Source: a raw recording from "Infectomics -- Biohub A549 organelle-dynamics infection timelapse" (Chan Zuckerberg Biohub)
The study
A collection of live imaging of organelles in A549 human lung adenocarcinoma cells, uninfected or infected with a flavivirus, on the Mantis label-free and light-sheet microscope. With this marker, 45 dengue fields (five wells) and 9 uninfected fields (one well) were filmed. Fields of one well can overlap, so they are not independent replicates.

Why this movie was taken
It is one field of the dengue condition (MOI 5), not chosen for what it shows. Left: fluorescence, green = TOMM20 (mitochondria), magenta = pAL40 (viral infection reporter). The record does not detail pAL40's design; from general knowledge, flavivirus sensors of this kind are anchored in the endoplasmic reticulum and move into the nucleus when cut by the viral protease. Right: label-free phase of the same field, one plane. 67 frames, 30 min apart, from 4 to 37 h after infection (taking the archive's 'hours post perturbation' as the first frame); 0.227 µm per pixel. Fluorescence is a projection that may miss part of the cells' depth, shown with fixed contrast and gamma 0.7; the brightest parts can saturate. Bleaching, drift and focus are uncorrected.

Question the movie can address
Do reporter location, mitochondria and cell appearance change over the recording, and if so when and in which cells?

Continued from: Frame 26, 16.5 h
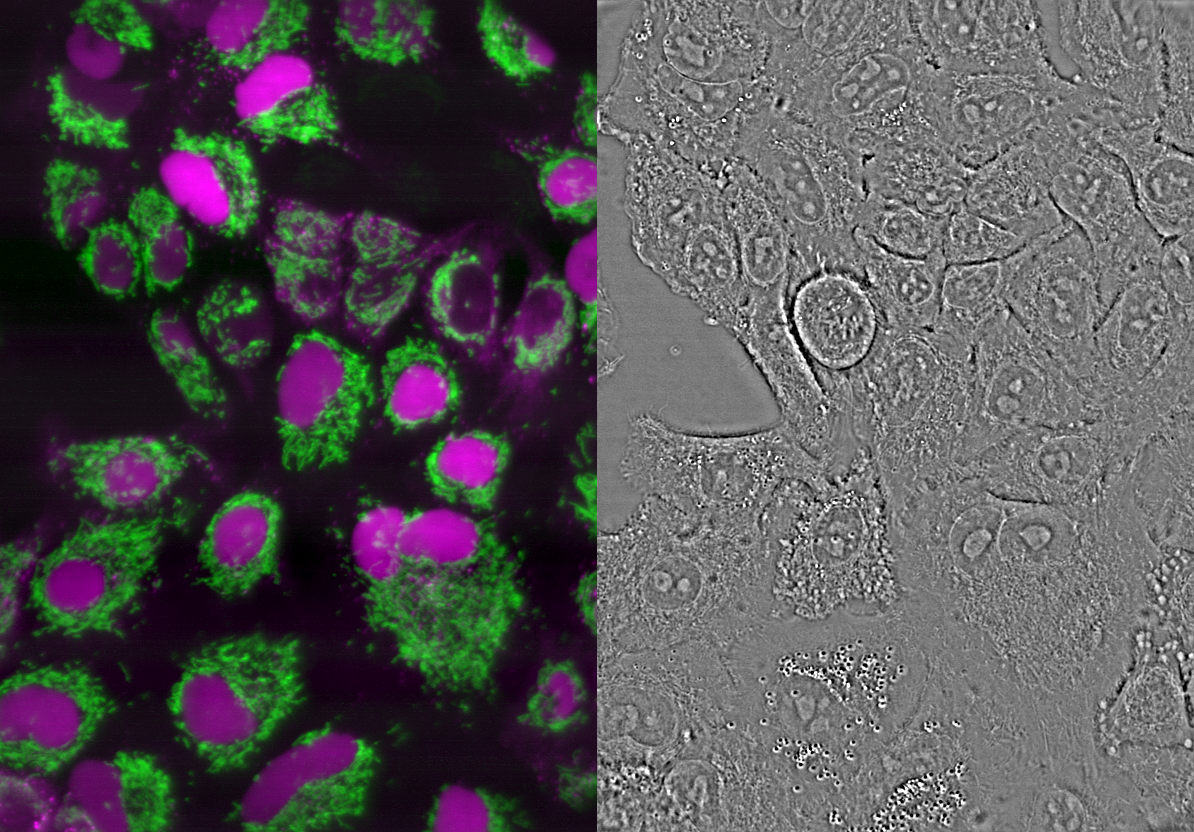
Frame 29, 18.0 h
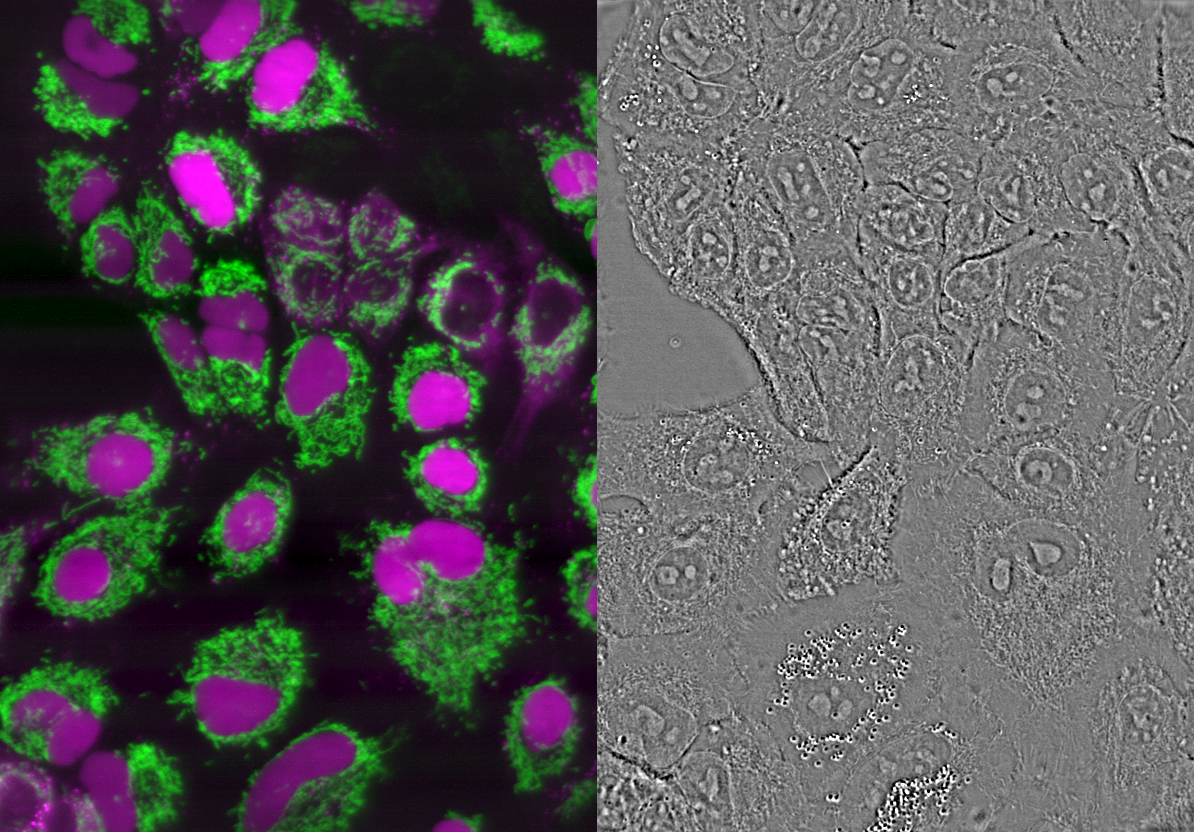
The sphere beside the open gap completes division, and its daughters quickly reload pAL40, which strengthens the case that reporter freed before mitosis stays soluble and import-competent. By 17 h it is two bodies, each with a small reporter-filled nucleus ringed by mitochondria. By 17.5 h the nuclei have enlarged and the mitochondria are lengthening into networks, so the mitotic clumping was reversible. At 18 h the two nuclei press together with mitochondria at opposite outer sides. They are probably adjacent daughters, but no boundary is clear enough to exclude incomplete cytokinesis. The daughter at the lower side edge also respreads and its nucleus enlarges.

A cell bordering the gap below gains smoother, stronger nuclear pAL40 without dividing, partly as mitochondria clear its nucleus, making it a likelier new activation. The candidate in the dark pair, by contrast, now shows a plainly dark nucleus inside a mitochondrial ring, so its earlier brightening was probably overlying signal. The cluster of four also stays unactivated, and mitochondria elsewhere remain filamentous.

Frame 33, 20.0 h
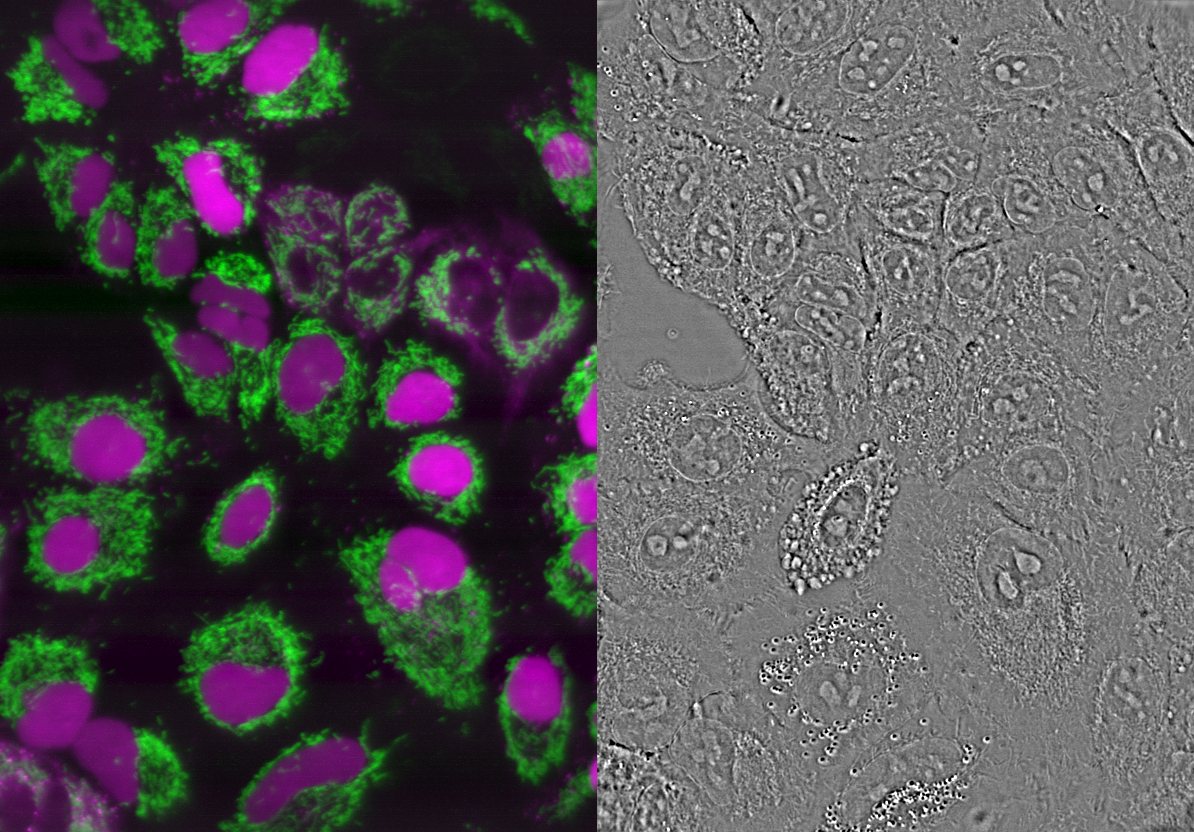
Nuclear pAL40 persists in most activated cells without widespread mitochondrial damage. The daughter formed in the 16 h division at the lower side edge, now below and beside the binucleate cell, still gains nuclear pAL40, by about a sixth over these two hours, as its nucleus enlarges. Continued cleavage and import could explain this so long after reassembly, although its mitochondria also shift aside and expose it.

The clearest change in cell shape is in the small bridging cell. It loses its pointed corners and by 20 h is a compact oval, bordered by large refractile beads and with a sharp rim around its intact nucleus. Its mitochondria tighten into a ring, and its nuclear pAL40 stays moderate. This cell has contracted and recovered before, but the beads, either blebs or vacuoles, are now more prominent. Another contraction is likely; early injury is possible, and respreading would distinguish them. The visible nucleus and nucleoli argue against mitosis.

The binucleate cell's nuclei overlap more as its mitochondria gather into a smoother mass. The nuclei of the daughters beside the gap become lobed, perhaps from crowding. The cluster of four and the dark pair remain unactivated, so neighbours still differ in infection state or timing.

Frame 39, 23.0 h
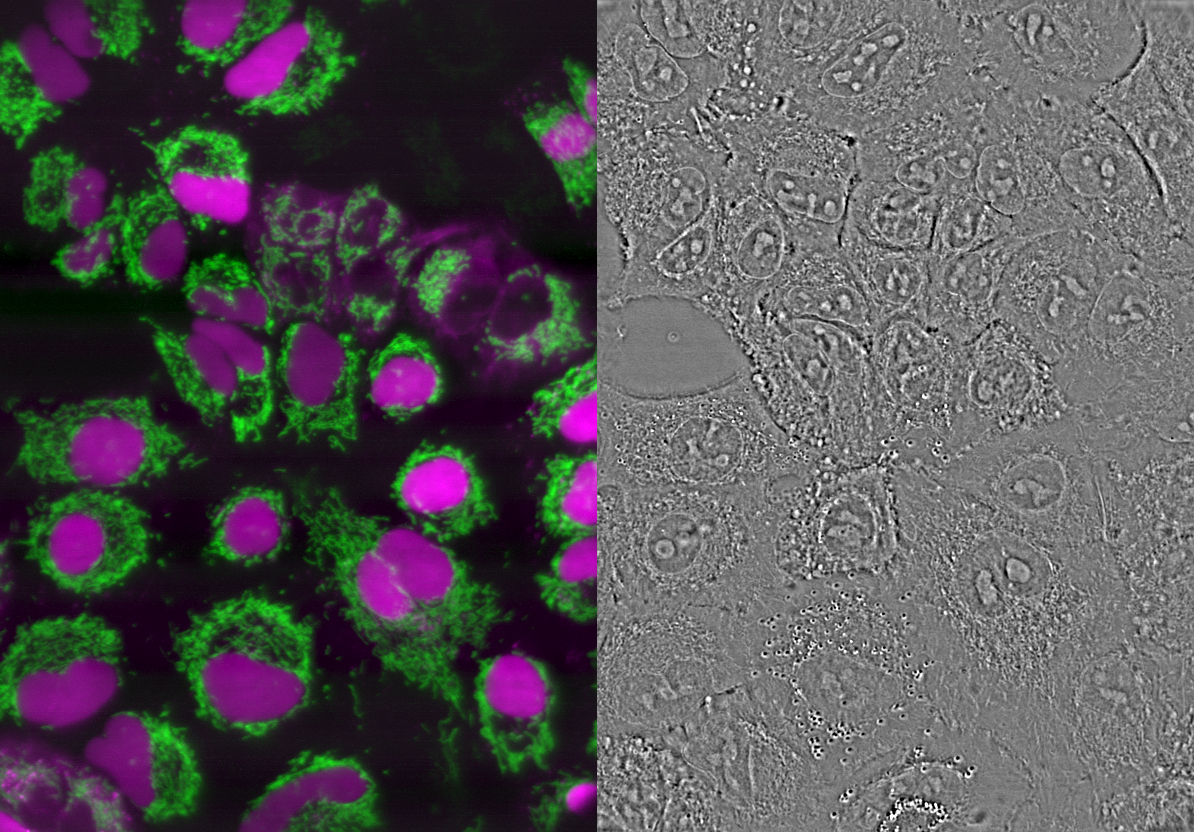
The small bridging cell recovers its shape, so its contraction at 20 h was at least partly reversible, although respreading does not exclude injury. It stays compact and beaded until about 21.5 h, then respreads over the next 1.5 h into a flat polygon. Its beads shrink, its nucleus rounds and its mitochondria remain an intact ring, so the beads were probably blebs or folded membrane from actomyosin contraction. One of the reporter-filled daughters of the 13 h division, just below the cluster of four, is now contracted and granular. Mitochondrial strands cross its nucleus from 20.5 h and mostly clear by 23 h, so its patchy pAL40 meanwhile reflects overlap rather than reporter loss.

The binucleate cell's mitochondria loosen from a dense mass into a wide filamentous network around both sides of its still-bright nuclei. In the upper cell of the granule-rich pair, the probable lipid droplets disperse from their perinuclear ring, perhaps through transport or flattening, while its neighbour keeps a dense rim of them.

The cluster of four and the dark pair remain unactivated, although one dark-pair cell gathers its mitochondria to one side. With that nucleus more exposed, its low pAL40 is clearer evidence against release.

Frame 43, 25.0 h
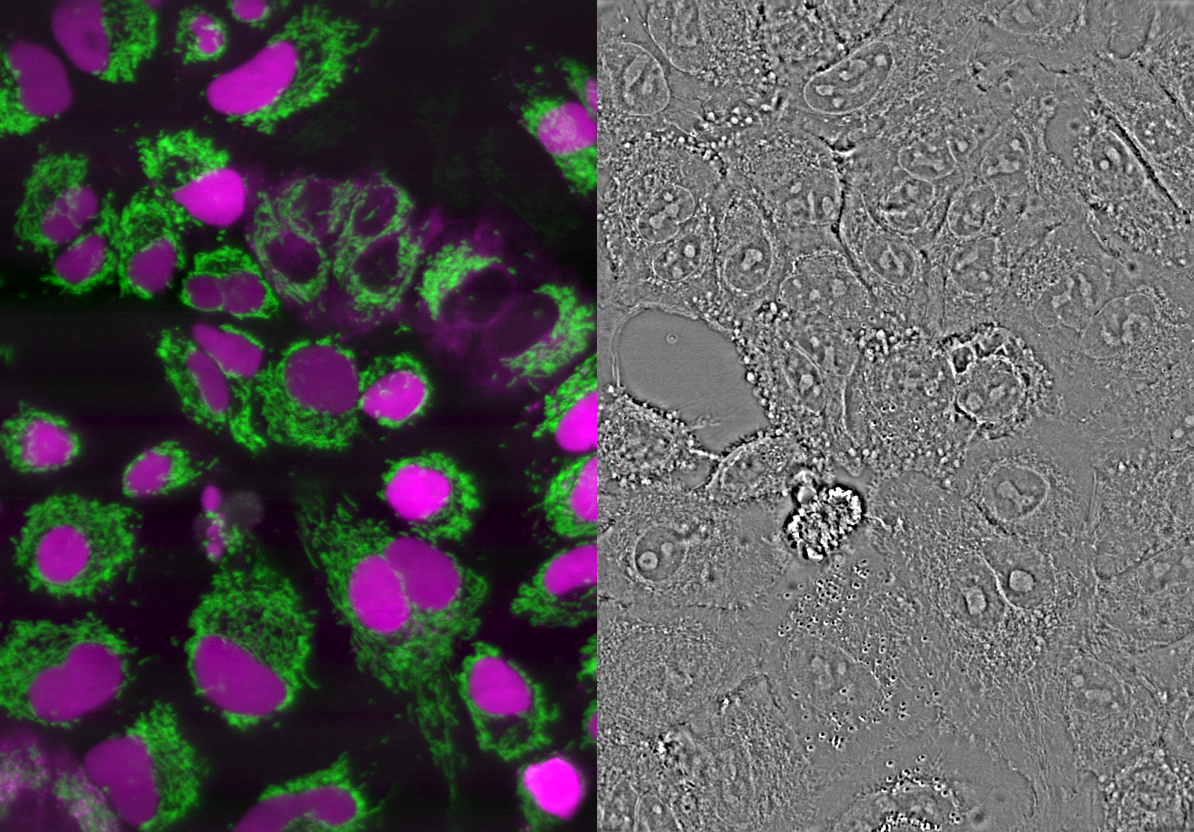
The small bridging cell dies, the first clear death followed in this field. It is still attached, with an intact nucleus and mitochondrial ring, at 23.5 h, but by 24 h it has collapsed into a refractile, blebbing mass. Its mitochondria shrink to a few clumps, and by 25 h pAL40 lies in small separate bodies, probably nuclear fragments. This speed and form suggest apoptosis. It carried nuclear reporter, so infection may have contributed, but other activated cells stay healthy.

Other reporter-positive cells keep dividing. The cell below the gap rounds by 24 h with diffuse pAL40 and becomes two daughters by 24.5 h, whose nuclei refill by 25 h, again suggesting re-import. A cell at the upper edge rounds by 24.5 h and apparently leaves two small reporter-positive daughters. A cell entering at the lower side corner is a sphere with dispersed pAL40 at 23.5 h; by 24-24.5 h a single attached cell, probably its daughter, has one of the brightest nuclei in the field, so much reporter must already have been free before mitosis.

The cluster of four shows dark nuclei among longer mitochondrial filaments; it and the dark pair remain unactivated.

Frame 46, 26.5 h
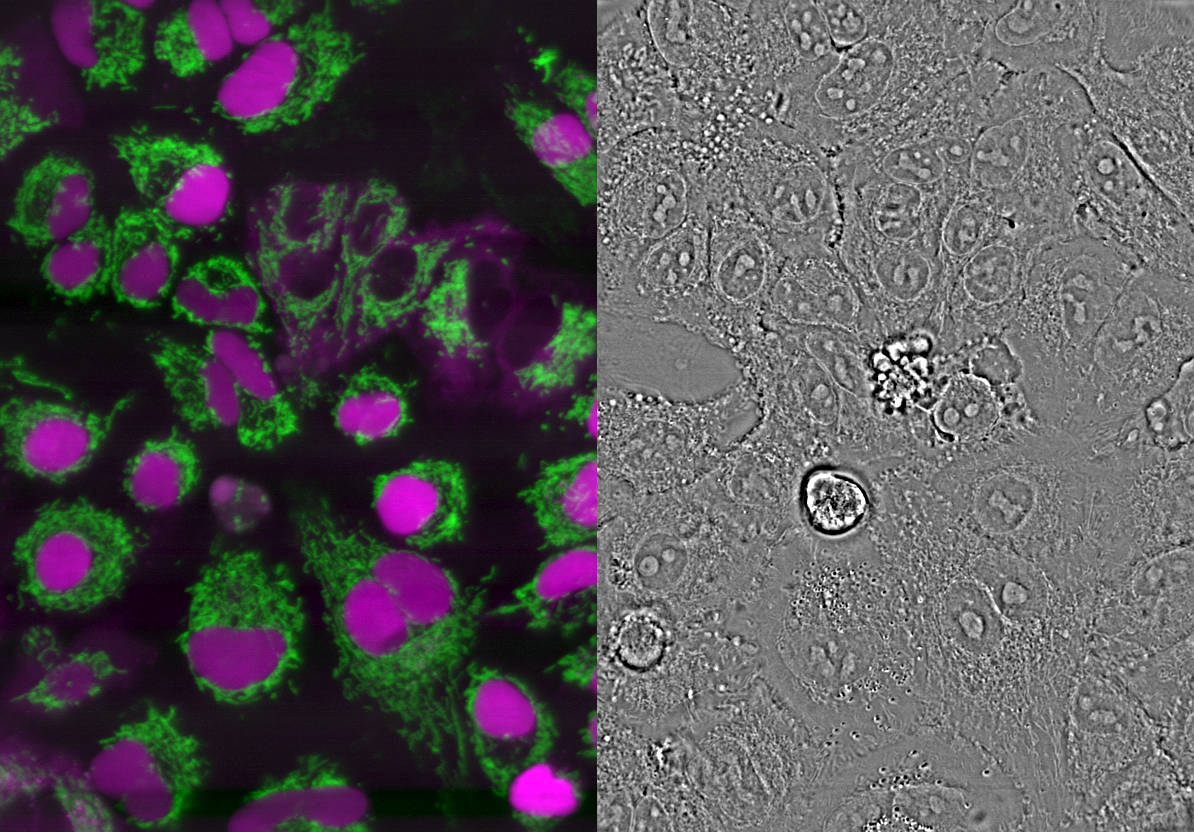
A second reporter-positive cell dies, next to the paired-nucleus daughters of the gap-edge division. At 25 h it is attached, with a large pAL40-filled nucleus and an extensive mitochondrial network, but by 25.5 h it has collapsed into a blebbing cluster and most of its TOMM20 and pAL40 signal is gone, perhaps lifted out of the imaged depth or lost through membrane rupture. Apoptosis is likely, with no mitochondrial warning resolved at 30 min sampling. Infection may contribute, but two deaths cannot establish this. The dead bridging cell condenses into a smoother sphere with only dim remnants.

Proliferation continues. A cell near the lower side edge rounds by 25.5 h, dispersing its nuclear pAL40; by 26.5 h a flat, weakly reporter-positive cell and a small round body lie there, probably unequally respread daughters. Earlier daughters at the upper edge and below the gap enlarge their reporter-filled nuclei, and the gap narrows as surrounding cells spread. The cluster of four and the dark pair remain unactivated.

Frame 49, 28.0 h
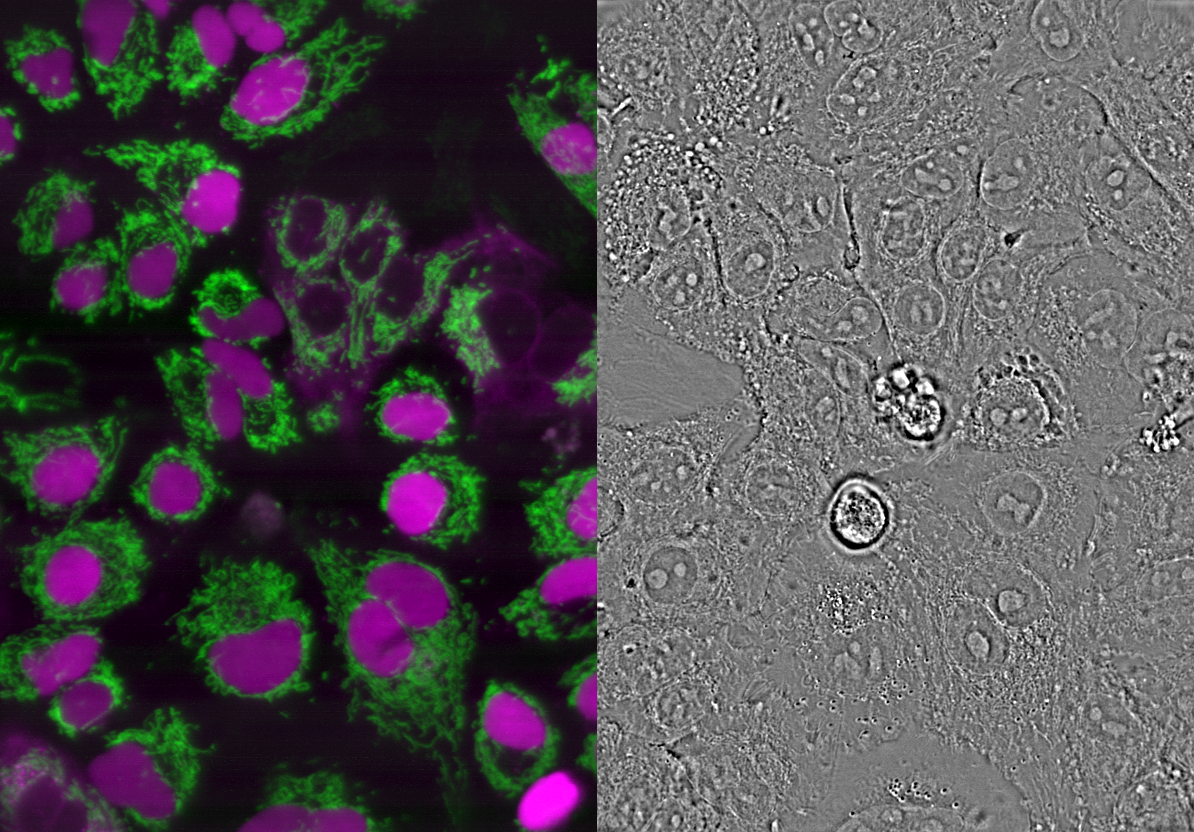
Division and death continue side by side among reporter-positive cells. The unequal pair near the lower side edge resolves by 27 h into two flattened daughters with pAL40-filled nuclei, confirming cytokinesis. At the upper side edge, another cell is rounded at 27 h with clumped mitochondria and, by 27.5 h, apparently leaves two small reporter-positive daughters.

A cell at the opposite edge, reporter-filled and spread at 26 h, is drawn in with its mitochondria broken into pieces at 26.5 h; by 27 h only a small blebbing mass with faint pAL40 remains in view: a probable third death, though partly outside the field. The dead cell beside the paired nuclei now shows a small TOMM20 cluster, perhaps a fragment re-entering the imaged depth. The dead bridging cell's pAL40 fades further.

The neighbouring contracted cell broadens again. In the upper daughter of the earlier gap-edge division, mitochondria gather into a compact ring in an indented nucleus. They may surround the centrosome and Golgi or virus-remodelled membranes; these markers cannot tell. TOMM20 and pAL40 dim together across the field from 26 to 27.5 h, but TOMM20 also dims in uninfected fields at that time, so this is probably imaging rather than loss of mitochondria or reporter. The cluster of four and the dark pair's visible nucleus remain unactivated.

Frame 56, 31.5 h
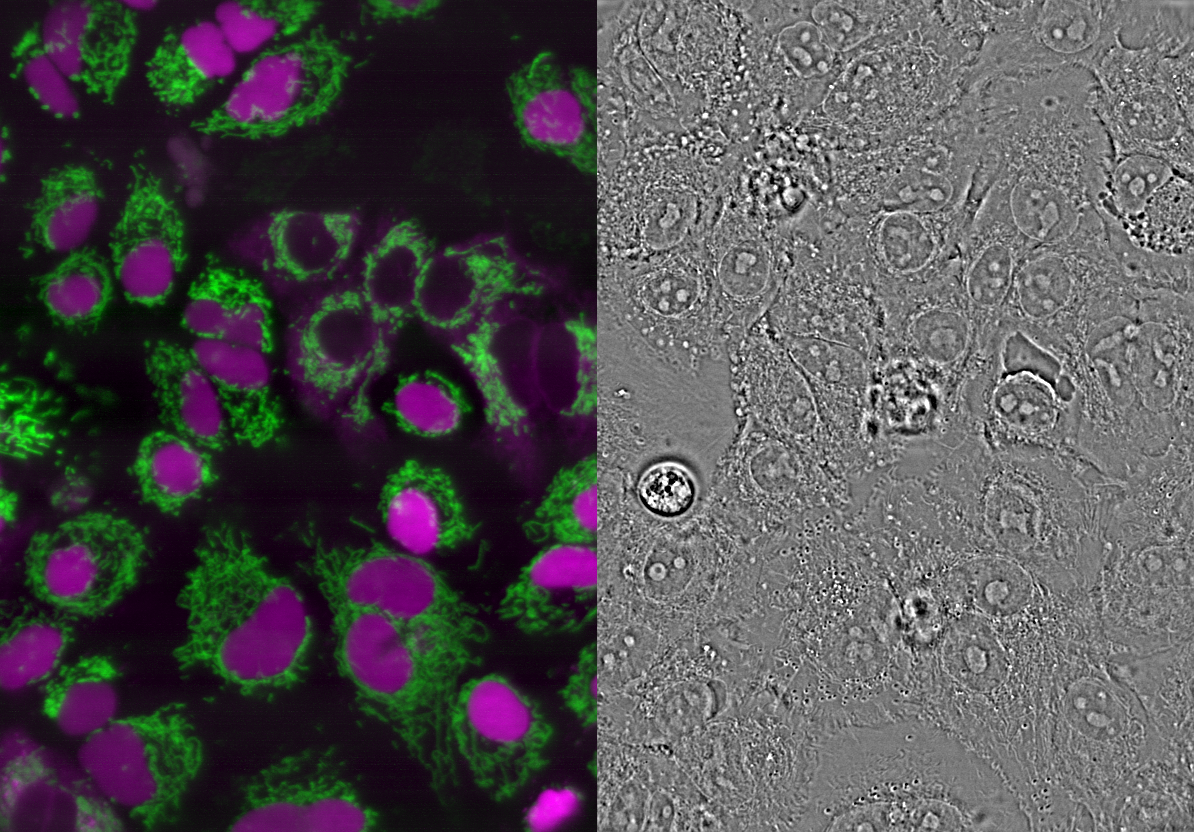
Death accelerates among reporter-positive cells: two more collapse in 3.5 h, making five deaths, all preceded by nuclear pAL40. One of the two strongly filled upper-patch sisters is still attached at 28 h, but by 28.5 h it is a blebbing cluster with scattered TOMM20 clumps and almost no pAL40; its sister stays intact. A cell at the open gap, born in the 24-24.5 h division, is spread at 29 h. By 29.5 h it has pulled in on retraction fibres around a shrunken but still reporter-filled nucleus, by 30 h it is blebbing with little pAL40 left, and by 31.5 h it is a smooth sphere. Contraction thus comes before loss of nuclear reporter here. Apoptosis is likely, and infection a growing suspect, but the binucleate cell and many other activated cells keep filamentous mitochondria. The dead bridging cell loses its spherical outline after 28.5 h, probably as its membrane fails.

Below the cluster of four, one activated cell contracts behind a sharp, folded edge, its mitochondria tightening around an intact nucleus; its fate is open. In the upper gap-edge daughter, the mitochondrial ring opens into a cap over an increasingly lobed nucleus. The binucleate cell's nuclear pAL40 declines, partly with the general dimming. The cluster of four and the dark pair keep dark nuclei.

